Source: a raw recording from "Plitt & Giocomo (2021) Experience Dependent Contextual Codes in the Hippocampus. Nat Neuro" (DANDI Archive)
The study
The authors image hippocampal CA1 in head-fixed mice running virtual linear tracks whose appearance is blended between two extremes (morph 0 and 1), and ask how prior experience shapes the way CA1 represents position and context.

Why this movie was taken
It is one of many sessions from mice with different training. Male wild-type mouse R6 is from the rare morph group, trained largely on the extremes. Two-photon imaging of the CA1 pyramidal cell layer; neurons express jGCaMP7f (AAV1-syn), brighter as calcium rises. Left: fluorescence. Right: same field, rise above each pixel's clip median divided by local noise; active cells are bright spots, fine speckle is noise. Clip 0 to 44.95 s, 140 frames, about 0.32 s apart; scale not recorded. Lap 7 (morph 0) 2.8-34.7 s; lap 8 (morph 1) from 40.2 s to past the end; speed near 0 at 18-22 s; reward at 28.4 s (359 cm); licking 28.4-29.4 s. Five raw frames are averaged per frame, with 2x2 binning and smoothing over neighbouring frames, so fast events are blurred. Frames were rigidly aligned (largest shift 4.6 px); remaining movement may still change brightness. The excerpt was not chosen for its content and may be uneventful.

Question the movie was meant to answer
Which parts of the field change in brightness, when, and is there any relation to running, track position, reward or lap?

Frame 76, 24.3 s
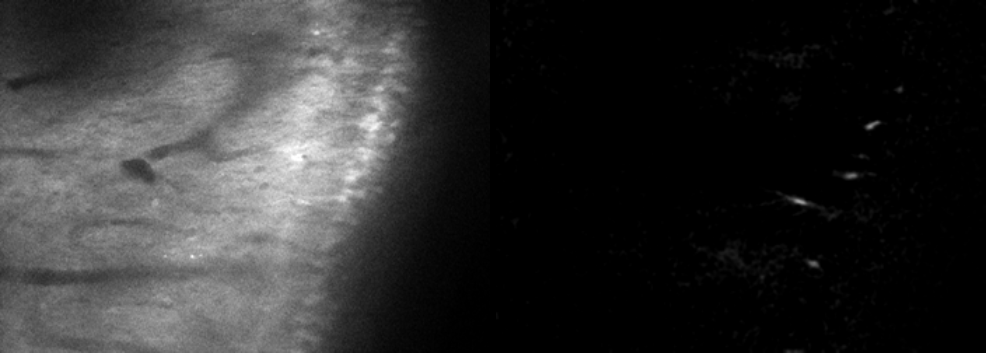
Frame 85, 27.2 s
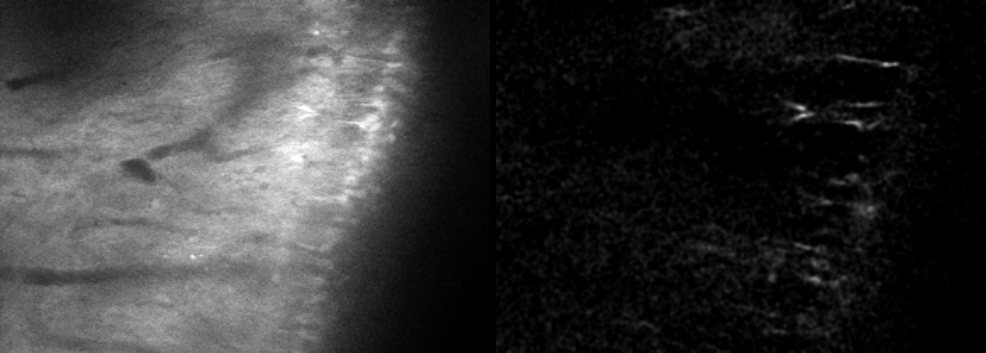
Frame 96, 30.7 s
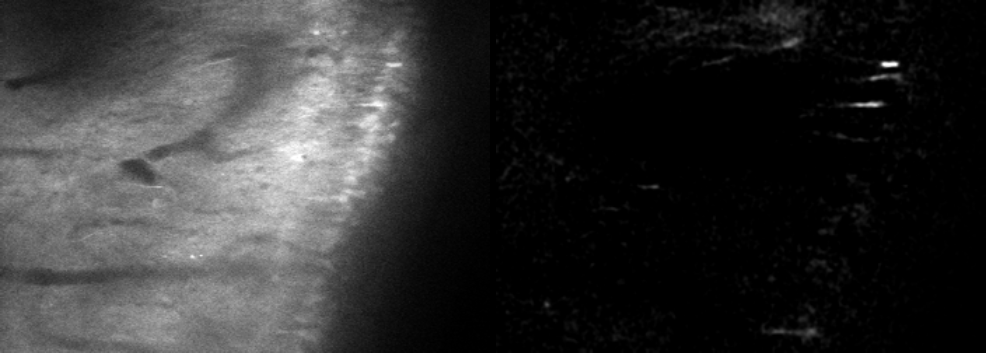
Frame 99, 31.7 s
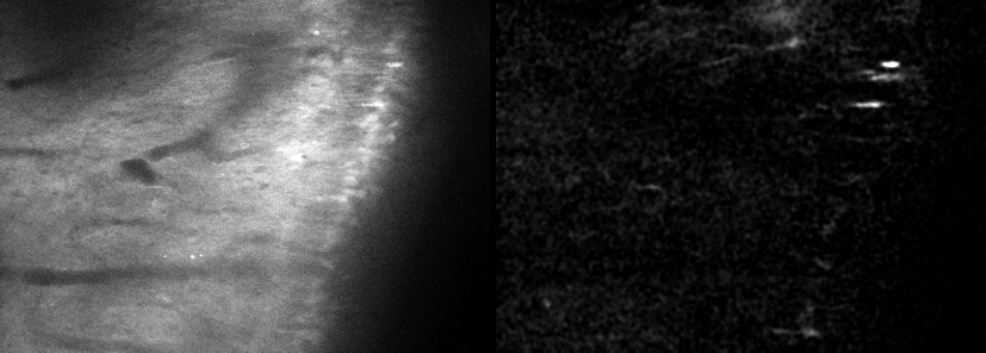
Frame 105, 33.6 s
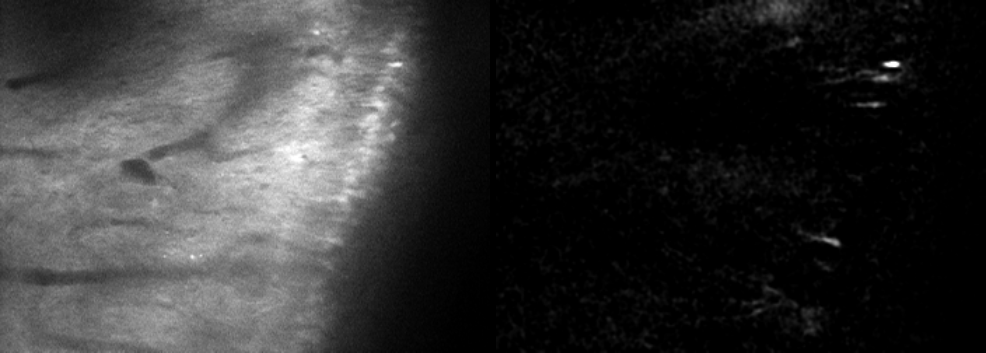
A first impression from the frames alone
Possible dark wake: tissue the band has just left stays quieter than its surroundings. Seen: when weak speckle spreads over the field (26.8-29.4 s and again near 33.3 s), the strip just vacated by the band stays darker than tissue on either side, most clearly at 28.1-29.4 s. Inference: the strip may have lowered resting calcium or excitability after the wave, a refractory trough that would help explain one-way travel. Alternative: the band's own passage raised those pixels' clip median and noise, which would create a dark strip artificially.

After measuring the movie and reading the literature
Faint dark strip behind a slow calcium wave
Behind a slow band of calcium signal in a mouse hippocampus the tissue looks dark, but it is only about 1.5% dimmer than later in the clip, part of the darkness is made by the display, and one wave with little recording before it cannot show whether the tissue was really quietened.

What is missing comes first. The decisive test, brightness before against after the band, cannot be run for most of the dark zone: rows 120-160 already held the band when the clip began. There is one wave, in one clip, and no other opened movie (0 of 5) has one. Raw unsmoothed data were not available.

A slow band of raised calcium signal crosses CA1 tissue beside the cell layer, from about row 168 to row 31 in 28 s. Behind it the right-hand panel is dark: at 26.8-29.4 s 5% of pixels in rows 100-140 exceed a low threshold, against 32% in uncrossed tissue. The observation is confirmed.

The processing could have produced much of the look. The panel shows only rises above each pixel's clip median, divided by noise. Bands without any undershoot, injected into uncrossed tissue, lower the later reading by 0.2-0.8%, a third to a half of the real offset. The 45 s excerpt matters too, because a longer clip would shift the median less.

It did not produce all of it. Against later baselines, which avoid the median problem, rows 100-160 are 1.5-1.7% dimmer; 13 of 15 blocks are negative. This is at about the 1st percentile of equal-height strips in uncrossed tissue, though one of five other movies has a strip further down. This evidence favours a real local offset.

Whether the band caused it is open. Of three testable strips in or beside the dark zone, two are brighter than before the band (+1.8, +1.3%) and one, the only one inside the core, is dimmer (-0.6%). With drift allowed for, they are +0.3 to +1.1, +0.1 and -0.9%. Rows 60-100 were already the darkest in the panel before the band came.

Reduced excitability has no positive support. The strip rises with field-wide events about as much as other tissue, but those may be movement, and a regression version was too variable. Rows 80-100 brighten again at 20.5-23 s, but the band is centred there then; rows 160-180 light again at about 35 s, so any refractory period there ended within about 25 s.

The band resembles the published artefactual microwaves after AAV-synapsin indicators, an inference since scale is missing; those authors state no post-wave neural depression. The source paper could not be opened.

Conclusion: a real but faint strip, exaggerated by display. A refractory wake is neither shown nor excluded. Low interest.

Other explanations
1. True post-wave dip in resting calcium, about 18%. For: the core offset, spatial coherence and footprint. Against: two of three testable strips show no dip against pre-arrival. A dip that lowers excitability has less support: at 26.5-28 s rows 60-160 rise 2.3-2.8% and rows 200-340 rise 1.8-2.9%; at 31.6-33.3 s 4.5-6.5% vs 3.3-4.2%. But those field-wide rises may be movement, the flanks were hand-picked, and regression gains vary without pattern (0.45-1.49), so this is weak evidence. Re-brightening of rows 80-100 (8.1, 1.9, 5.6%) happens when the band is centred at row 81, so it may be the band itself; rows 160-180 do light again at about 35 s, roughly 25 s after the band left.
2. Quieting around the active zone, both ahead and behind, about 12%. For: dim zones ahead at 4.5-10 s and behind. Against: slow drift gives the same; one clip cannot separate them.
3. Focus or movement changes, about 5%. In-plane shift is at most 0.1 px, but the cell-layer edge dims around the stop at 20-22 s, so a focus change is possible.

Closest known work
Nearest: PMC11265795 (Masala et al., eLife 2024; opened in parts), aberrant Ca2+ microwaves in CA1 after AAV-synapsin indicators including jGCaMP7f, 200-300 um wide, 5-25 um/s, not seen with Cre-dependent expression. Same: promoter, indicator, slow confined band. Different: AAV9 for their jGCaMP7f, no scale here so speed cannot be matched, and this field includes tissue beside the cell layer. They write that the waves, unlike seizures and spreading depression, have no postictal and no post-wave neural depression; they did not evaluate effects on physiological activity. Left as new: only an unproven dip of about 1% behind the band.
PMC8032960 (abstract only): baseline choice strongly changes calcium imaging conclusions.
PMC3948616 (abstract only): theory of travelling waves with refractoriness.

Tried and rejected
Pre-arrival baseline 4.5-9 s for rows 120-160: the band is on them, giving false drops of about -4 to -11%. Times before 4 s: field-wide flash at about 2.9 s. Same-row tissue at x 20-80 as reference: same sign in the core. Other later baselines: core stays negative; rows 60-100 change size and sign. 20th-percentile baseline: only a faint trough remains. Gain regression against the reference: too variable to use. Positive control: the same measurement detects the band at about +8 to +13%. My first draft called the offset comparable to regional variation and counted four of five strips; the strip-scale null and the window mismatch made me narrow both.

